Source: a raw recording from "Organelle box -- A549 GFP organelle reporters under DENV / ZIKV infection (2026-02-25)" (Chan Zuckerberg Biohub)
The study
Live A549 human lung adenocarcinoma cells, each well carrying one GFP-tagged organelle marker, were imaged in 3D every 6 h on a spinning-disk confocal under four conditions: two uninfected replicate wells, Dengue virus and Zika virus. The collection allows organelles and cell shape to be compared with and without infection.

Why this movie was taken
It is one uninfected control field (well B3) of 17 for this marker, not chosen for what it shows. Left: GFP-tagged NCLN, an endoplasmic reticulum marker, as a maximum projection that may not span the cells' whole depth; gamma 0.7, fixed contrast, brightest parts can saturate. Right: label-free phase reconstructed from brightfield, one plane, same field. Scale 0.352 µm per pixel. There are only 4 frames, at 0, 6, 12 and 18 h after the first; in infected wells filming began a few hours after virus was added. Cells can move, divide or detach unseen between frames. There is no nuclear or infection channel, and no added correction for bleaching, drift or focus. Fields of one well may overlap.

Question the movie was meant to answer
Without virus, do the reporter's brightness and distribution, and the cells' number, shape and arrangement, change over 18 h, and if so how?

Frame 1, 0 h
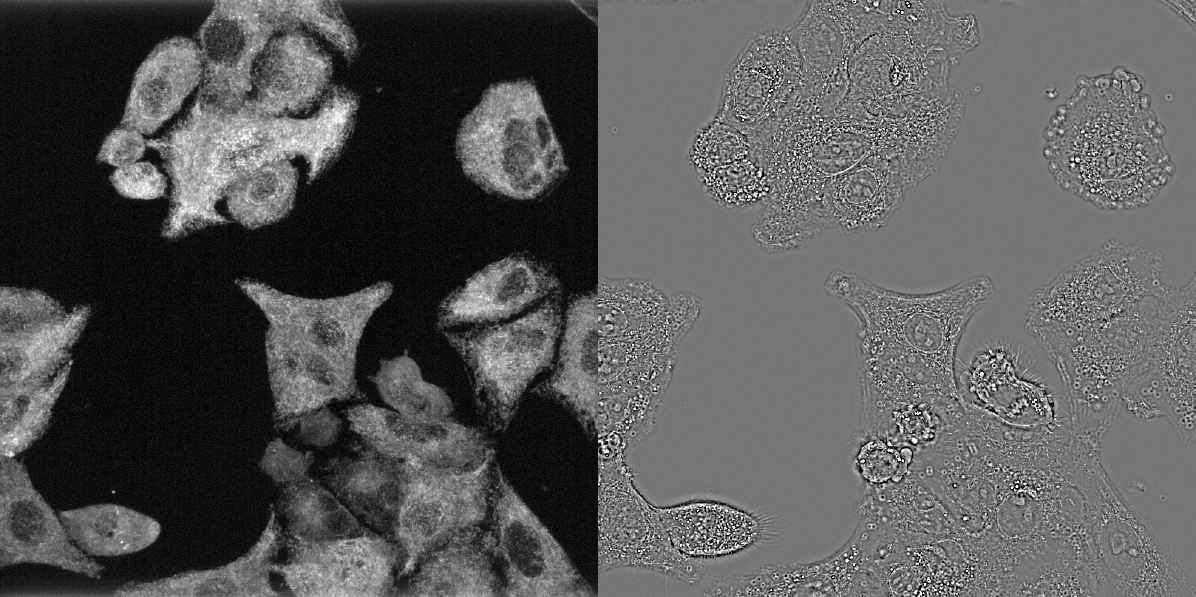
These are A549 lung adenocarcinoma cells, an epithelial line that grows as flat, adherent islands. The tagged protein, NCLN (nicalin), sits in the ER membrane. In other work it partners with NOMO and TMEM147 at ribosome-bound Sec61 translocons, where multi-pass membrane proteins are inserted (PMC7505659), so its signal maps the ER network. Dengue and Zika viruses remodel ER membrane into replication sites; this uninfected field asks how much ER and cell shape vary over 18 h without them.

The ER fills the cytoplasm almost to the cell edge as a fine-grained mesh, densest around the nuclei and thinning toward some margins. Nuclei exclude NCLN, and some carry a faint rim, as expected where the ER continues into the nuclear envelope. Reporter level differs between neighbours, probably through expression and how densely ER is packed.

The culture is subconfluent: cells cover a little under half the field, with open substrate between islands. One cell stretches between two anchored corners with concave edges, suggesting tension, and appears to hold more than one nucleus. An isolated cell is ringed by blebs that contain little ER, and several dark areas inside it may be nuclei or vacuoles. Several cells are compact and granular. Some lie in adjacent pairs of similar NCLN level, and one is two-lobed, so recent division is the likeliest reading for these. A lens-shaped one with fine retraction fibres may be pulling in to divide. Migration or death cannot be excluded from one frame.

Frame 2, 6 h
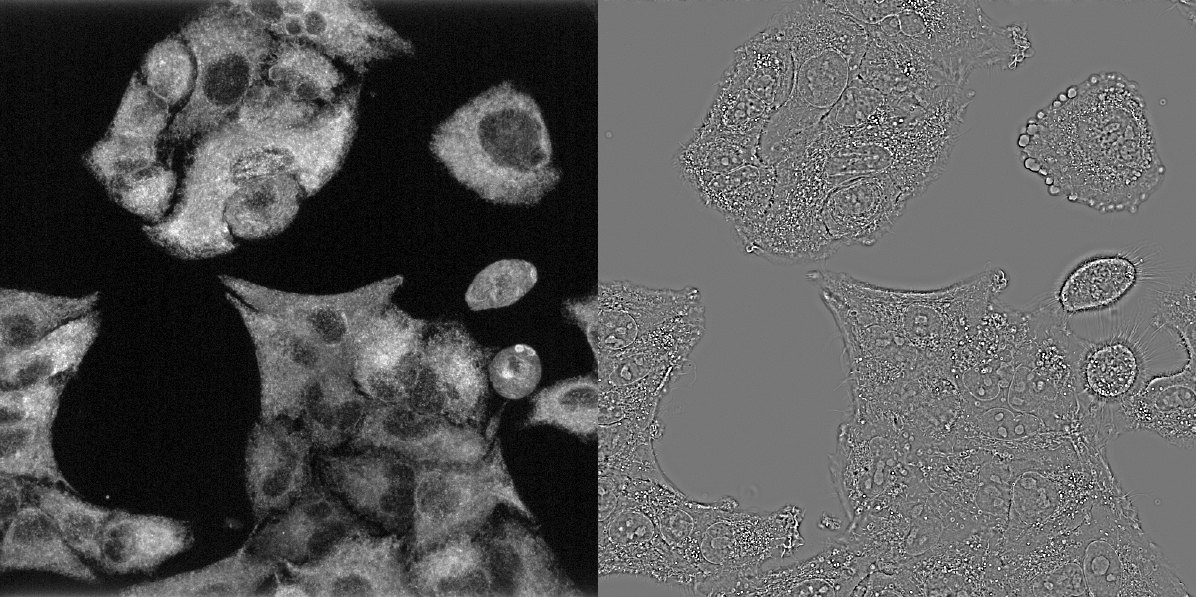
Cells here are cycling between compact and spread states while the ER keeps its layout. The compact, granular cells of 0 h, both in the central island and at the edges of its neighbours, are now replaced by flat cells with clear nuclei. This favours respreading, in several cases probably after division, and weakens the idea that they were dying. Where the lens-shaped cell lay beside the left island, there are now two flat nucleated cells. The two-lobed cell may have become the pair with dense perinuclear ER beside the stretched cell, though 6 h is too long to prove lineage.

Where two spread cells lay at 0 h, two rounded ones now sit amid radiating retraction fibres. They have probably pulled in for mitosis, leaving adhesions behind: NCLN no longer outlines a clear nuclear void in either, as expected once the nuclear envelope breaks down. No chromosomes are labelled to confirm it, and in HeLa cells partly detached interphase cells also round up with retraction fibres (PMC10165398).

The stretched cell's anchored corners have moved apart, from roughly 53 to 63 µm. Its NCLN is only about 6% dimmer, no more than the cells of the field as a whole, so this is not evidence of thinning. The isolated cell still blebs but remains spread, which argues against rapid apoptosis; NCLN now outlines one large nucleus-like void.

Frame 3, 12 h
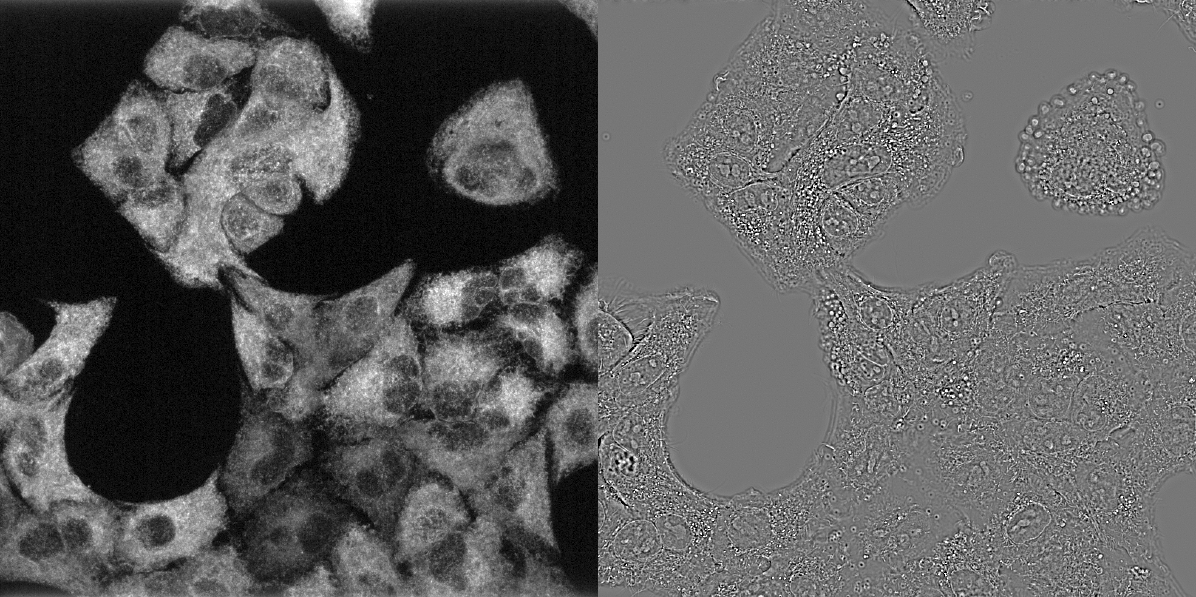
The two rounded cells have probably divided and respread, which supports the earlier mitotic reading. Their site now holds flat cells with no retraction fibres left, and more cells than before. Two of these mirror each other, with nuclei close together and bright NCLN massed on the far sides, as recently separated sisters might; the division itself fell between frames. NCLN membrane lines their lobed or subdivided nuclear voids, perhaps irregular nuclei or micronuclei. Their brightness more likely reflects ER packed densely beside the nucleus than increased expression. Cell thickness explains it poorly, because the rounded cells, presumably the thickest, were dimmer in projection. In the upper island, a compact cell has likewise given way to two small neighbours. A cell cut off by the field edge at the left island has rounded up amid retraction fibres.

Growth and migration are closing gaps, and cells now cover about 61% of the field, against 52% at 6 h. The upper island now touches the stretched cell's corner, and the left and central islands have joined below, leaving a smooth, concave free edge. The stretched cell's territory now looks like at least two cells, so calling it one multinucleate cell may have been wrong.

The isolated cell blebs more but stays attached, with ER filling its body.

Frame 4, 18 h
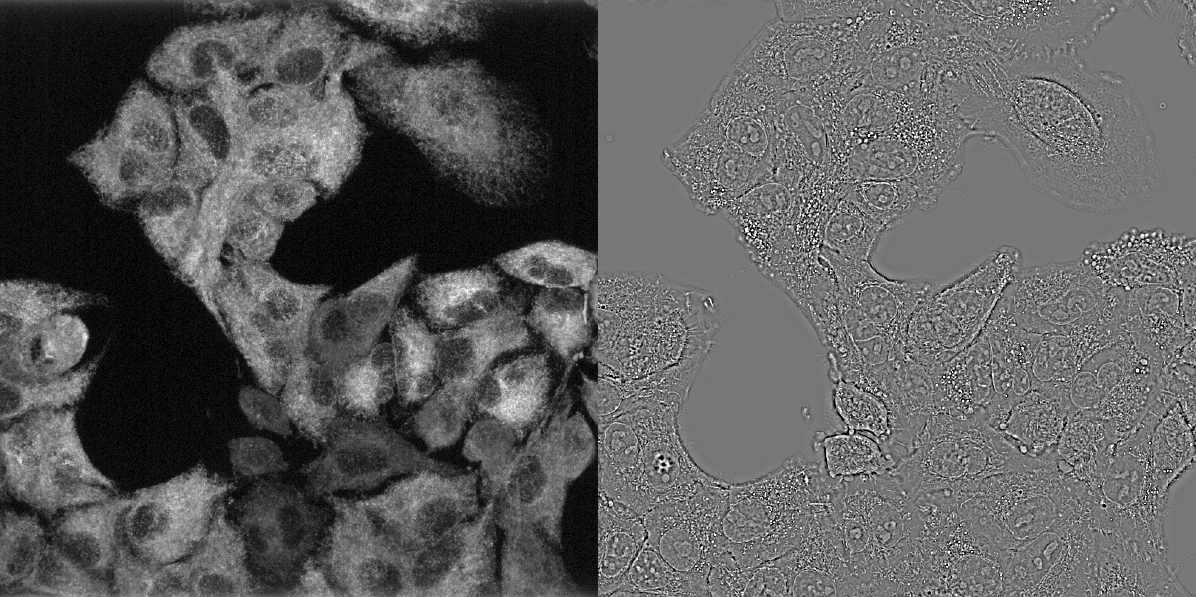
The isolated cell has stopped blebbing and spread, assuming it is the same cell after 6 h. A broad, smooth lamella now fans away from the upper island, while its rear touches that island. Cortical contractility has probably eased and actin-driven protrusion taken over. Its NCLN thins from the cell centre into a lacy network in the lamella. Its signal has fallen by nearly 30%, well beyond the field's 9%, so spreading of the ER probably adds to the general dimming. In gap-edge epithelia, ER likewise forms tubules at convex, crawling edges (PMC12527913). If it is the same cell, its recovery argues against the blebs being apoptotic. Another cell, at the right-hand island's edge, is blebbing now.

A rounded, granular cell in the left island has short retraction fibres and a sharp NCLN-free slit, about 3 by 8 µm, beside bright ER. It may be in mitosis with its chromosome plate seen edge-on; a vacuole could look similar.

At the lower gap, two small, compact neighbours with equally weak NCLN sit where one weakly labelled cell lay. They are probably new sisters sharing its reporter level. A similar weak pair was compact here at 0 h, so pulling in without division is also possible.

The junction between upper island and stretched cell has widened into a multicellular bridge. The remaining dim wedge holds two nuclear voids, so binucleation is possible again.

Across this uninfected field, shape and arrangement changed greatly over 18 h, cover rose from 46 to 65%, and cell number probably rose. Mean NCLN per cell area fell about 15%, but its mesh-like, perinuclear layout persisted.

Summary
Uninfected A549 cells remodel the ER together with cell shape: NCLN-bearing membrane stays a perinuclear mesh while the cells pull in, spread, probably divide and join neighbours. At 0 h the islands were separate, and several cells were compact and granular, some in pairs like new sisters. By 6 h flat cells occupied those sites, while two others had rounded up amid retraction fibres and lost a clear nuclear void, probably in mitosis. By 12 h more, flat cells filled their site, two with bright NCLN on opposite outer sides. The upper island now touched the stretched cell's region, and the left and central islands had joined below. By 18 h the upper contact had widened into a multicellular bridge. The isolated cell, which blebbed from 0 to 12 h, had probably become the cell with a broad lamella touching the upper island, its ER thinned into a lace. Two compact, weakly labelled cells, probably sisters, had appeared at the lower gap, and another cell was blebbing. A rounded cell in the left island held an NCLN-free slit that may be a chromosome plate. No division was followed from mother to daughters.

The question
Partly answered. Cell shape and arrangement changed clearly: compare separate islands at 0 h, rounded cells at 6 h, joined islands at 12 h and the spread cell at 18 h. Cells covered 46% of the field at 0 h and 65% at 18 h. Cell number probably rose, with one cell apparently replaced by two at several sites, but migration across the field edge and the lack of a nuclear marker prevent a firm count. NCLN kept its perinuclear, mesh-like distribution in all four frames. Its mean brightness per cell area fell about 15% over 18 h, although total signal rose with cover. Three other uninfected fields, from both wells, dimmed by about 10 to 16%, so modest dimming is normal without virus. Spreading, bleaching or lower expression could cause it and cannot be separated here; fine-scale image sharpness stayed steady, which gives no sign of focus loss. Infected wells should be judged against this baseline. One field cannot represent all 17, nor show what infection adds.

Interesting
1. The isolated cell blebbed at three consecutive time points, then apparently spread once in contact with an island. In another field of this well, a solitary cell blebbed at all four time points. Blebbing may therefore mark weakly adherent, lone cells, through high contractility or weak membrane–cortex attachment, rather than death. Confidence is moderate, because identity across the last 6 h is inferred. Minute-scale imaging with actin and myosin reporters, plus ROCK inhibition, would test it.

2. One upper-island cell carries NCLN specks or stripes across its nuclear void in all four frames. They could be nuclear-envelope invaginations or merely ER lying above the nucleus in projection. The pattern is fairly sure, its meaning unsure. Single z-slices with lamin and DNA labels would separate these.

3. The lower-left gap kept a smooth, concave left and lower edge from 12 to 18 h while it shrank by about a fifth, much as in each earlier interval. Its cells may be pulling on a shared actin cable; in other epithelia concave edges close by such purse-string movement and hold sheet-like ER, whereas convex edges crawl and hold tubular ER (PMC12527913). The shape and shrinkage are clear, the mechanism speculative. Actin and focal-adhesion imaging, laser cutting of the edge and finer ER imaging would test it.

